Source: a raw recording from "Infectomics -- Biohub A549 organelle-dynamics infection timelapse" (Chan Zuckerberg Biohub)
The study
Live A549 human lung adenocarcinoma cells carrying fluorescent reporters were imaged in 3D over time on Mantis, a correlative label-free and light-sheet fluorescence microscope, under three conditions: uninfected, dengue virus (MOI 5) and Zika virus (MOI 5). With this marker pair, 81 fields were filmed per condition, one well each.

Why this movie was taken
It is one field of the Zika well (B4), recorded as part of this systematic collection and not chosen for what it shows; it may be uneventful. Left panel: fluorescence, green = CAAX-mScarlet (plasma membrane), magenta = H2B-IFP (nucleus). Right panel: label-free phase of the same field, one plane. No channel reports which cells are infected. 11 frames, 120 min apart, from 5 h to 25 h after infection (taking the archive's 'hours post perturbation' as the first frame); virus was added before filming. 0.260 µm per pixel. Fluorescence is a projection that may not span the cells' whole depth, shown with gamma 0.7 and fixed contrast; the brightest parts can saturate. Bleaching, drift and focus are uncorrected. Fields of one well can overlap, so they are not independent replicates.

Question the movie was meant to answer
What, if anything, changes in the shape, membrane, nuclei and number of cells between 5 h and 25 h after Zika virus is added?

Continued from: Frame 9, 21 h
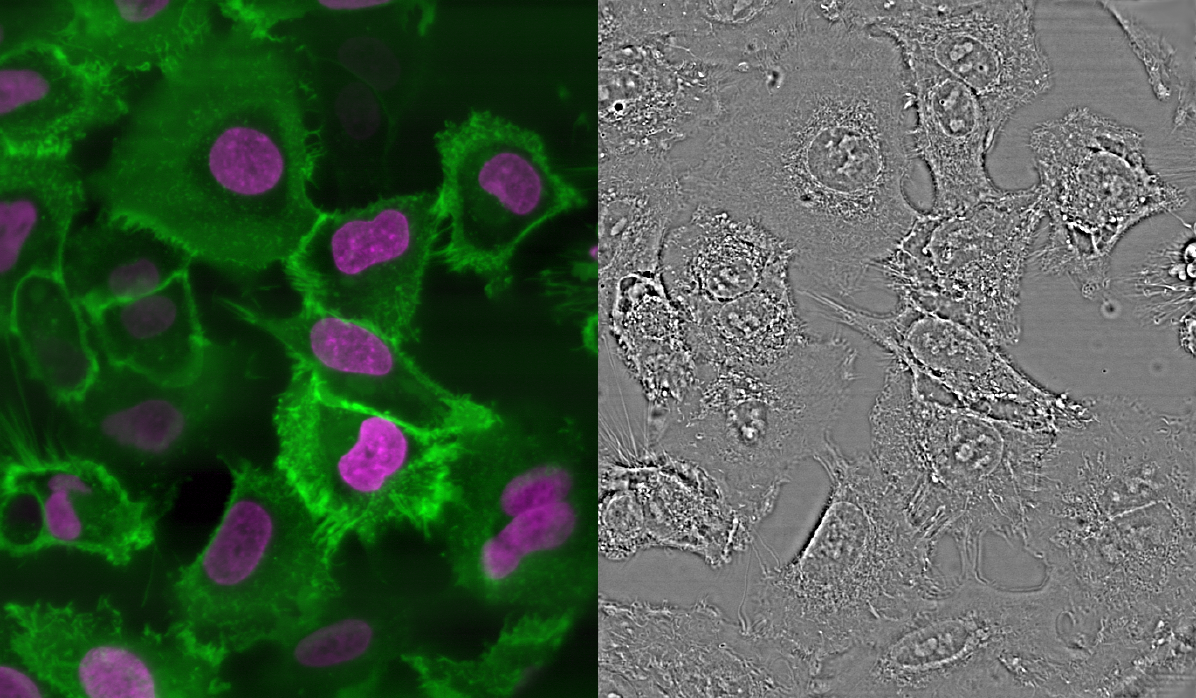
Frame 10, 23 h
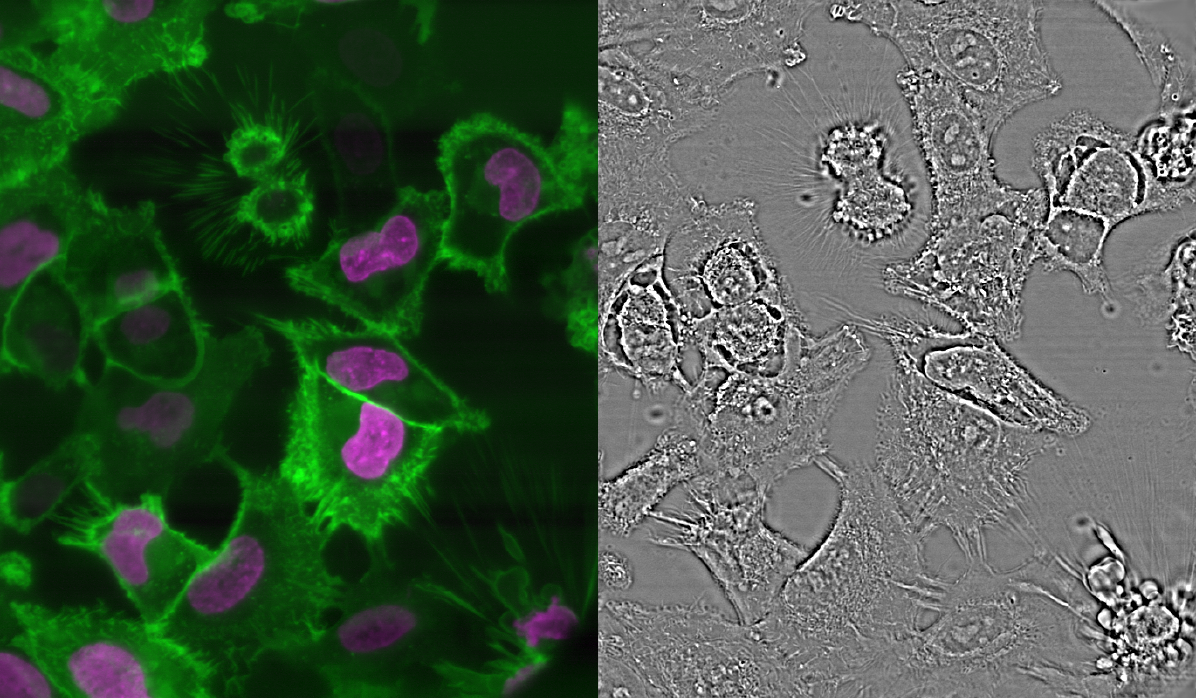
Division, probable death and an internal change in several survivors now occur side by side. The large upper cell has rounded and is apparently in cytokinesis: two compact lobes joined at a narrow waist sit where it was spread, with CAAX-labelled retraction fibres radiating over its former footprint. Its H2B is almost lost, leaving a faint signal in each lobe, probably because the rounded lobes lift the chromatin above the projected depth, so segregation can only be suspected.

At lower right, the spread material around the two overlapping nuclei has collapsed, leaving long fibres, large membrane blisters and at least one small, irregular H2B mass. This is the strongest sign of death in an attached cell so far, probably apoptosis-like. Zika could cause it, but so could other stress, and the second nucleus's fate is unclear. Two more refractile, rounded bodies sit at the right edge, where a cell was beading at 21 h, and are too cut off to diagnose.

In the attached dim sisters, their left neighbour and the upper-right cell, thick phase boundaries now enclose the nucleus with granular cytoplasm, and smooth, rounded compartments lie beside them. The upper-right nucleus is indented. Dilated vacuoles or a walled-off perinuclear organelle region would both fit.

At lower left, the constricted nucleus has regained one kidney-shaped outline and a dim-H2B cell now lies apart, arguing against fragmentation and cell-in-cell.

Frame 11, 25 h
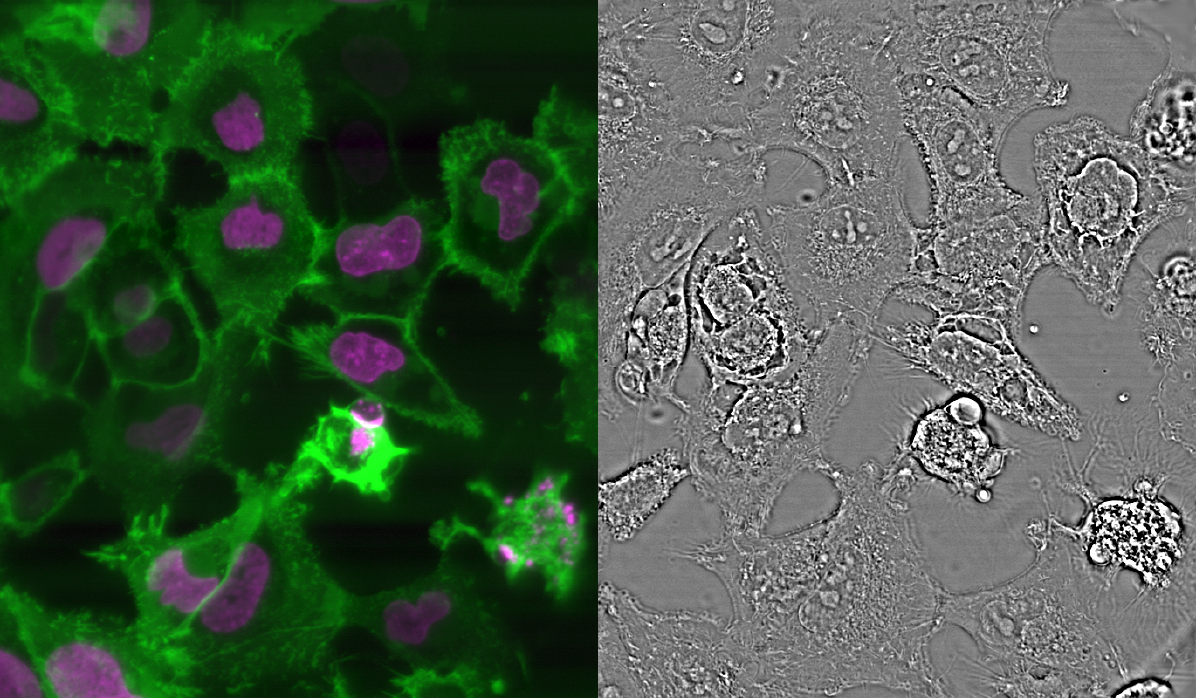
Death becomes unmistakable in two attached cells, while division succeeds nearby. The bright-H2B cell in the centre, flat with an intact nucleus at 23 h, has collapsed into a dense, spiky, CAAX-rich body. Its H2B is now a small condensed mass, with more chromatin forming a crescent in a rounded bleb, as expected if caspases drive apoptotic contraction and chromatin condensation.

At lower right, a dense, blebbed cell holds many scattered H2B fragments, supporting apoptosis-like nuclear breakdown. It is the cell collapsing at 23 h or its sister; it lies about 20 µm from the earlier mass, over the pair's former place, so it is probably only loosely held. No intact nucleus of the pair remains. Refractile bodies cut by the right and bottom edges may be further deaths.

In other work, Zika drove apoptosis in A549 cells lacking RIG-I, while wild-type A549 cells survived low-dose infection for six days (PMC7349056). Virus-induced killing at MOI 5 by 25 h is therefore possible but unproven without an infection marker.

The two lobes at 23 h have become flat daughters with separate interphase H2B nuclei, confirming division. The dying cell's upper neighbour stays spread after losing their border. The upper-right cell has lost its distinct lower compartment but keeps a thick boundary around a more deeply indented nucleus, as the dim sisters keep theirs. Overt death is therefore late and patchy here.

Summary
A549 cells here remodel actin, membrane and adhesions to crawl and divide, while CAAX-mScarlet reports membrane shape and H2B-IFP reports nuclear state. From 5 to 15 h they moved by ruffles and lamellae, pulled in tails on retraction fibres and repeatedly broke and remade contacts. Four divisions were apparently completed by 11 h (two at 5-7 h, then 7-9 and 9-11 h). By 15 h new CAAX-rich borders had formed and no attached cell was clearly dying. Between 17 and 21 h a few granular or contracted cells appeared, but some respread, so rounding alone did not predict death. From 21 to 23 h several attached cells developed thick phase boundaries around the nucleus and nearby cytoplasm. From 23 h fates diverged. The large upper cell divided into flat daughters by 25 h. At lower right, the pair apparently born at 5-7 h collapsed at 23 h, and scattered chromatin lay there at 25 h. A central cell, intact at 23 h, was shrunken with condensed H2B by 25 h. The deaths look apoptosis-like. Zika could have triggered them, but so could other stress.

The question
The movie answers partly: it shows what changes, but not whether Zika causes it. Shape and membrane changed throughout, mostly through reversible migration and ruffling (5-15 h), with contraction more noticeable from 17 h. Nuclei stayed largely intact to 21 h; one irregular, shrunken H2B mass appears at 23 h, and clear condensation and fragmentation at 25 h in two attached cells. Strongly contrasted phase structure (rounded cells, dying bodies and perinuclear boundaries) rose from about 5% of the field at 21 h to 12% at 23 h. It reached about 6% by 25 h in two other fields of the Zika well, but stayed below 3.5% in three uninfected fields, one of which still showed a refractile body at 25 h. This supports a late infection-associated change, though each condition is one well. Divisions added cells (by 7, 9, 11 and 25 h) and deaths removed at least two. Visible nuclei stayed near 17-21 by approximate count, while the uninfected fields gained cells; the other Zika fields gained too, and cells cross the edges, so no growth effect can be claimed. H2B fades in infected and uninfected wells alike, so its dimming is not a viral effect. No infection marker identifies infected cells.

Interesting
1. From 21-23 h the dim sisters, their left neighbour and the upper-right cell have thick phase boundaries around their nuclei and CAAX-poor perinuclear zones, and the upper-right nucleus becomes deeply indented. Comparable thick boundaries were not seen in the three uninfected fields at the times viewed. Zika replication vesicles cluster beside the nucleus in most infected A549 cells by 24 h, and a vimentin cage encloses such clusters in flavivirus-infected cells (PMC13288479), so replication compartments could be pressing on the nucleus; dilated vacuoles or thicker cells cut by a shallow projection would look similar. Confidence is low to moderate. Staining for viral envelope or dsRNA with ER and vimentin markers, plus full-depth stacks, would test it.

2. The left dim-H2B cell contracted (17 h), respread (19 h) and contracted again (21 h). It may be cycling through actomyosin contractility or recovering from stress. The shape changes are fairly certain; the cause is not. Imaging every few minutes with a myosin or RhoA reporter, in infected and control cells, would help.

3. The central cell collapsed within one 2 h interval beside a surviving neighbour. Cells may differ in viral load, in interferon response (RIG-I sensing protects A549 cells from Zika-induced apoptosis, PMC7349056) or in apoptotic threshold. The death is near certain, the explanation open. A caspase-3 reporter, an infection reporter and caspase inhibition would separate these.

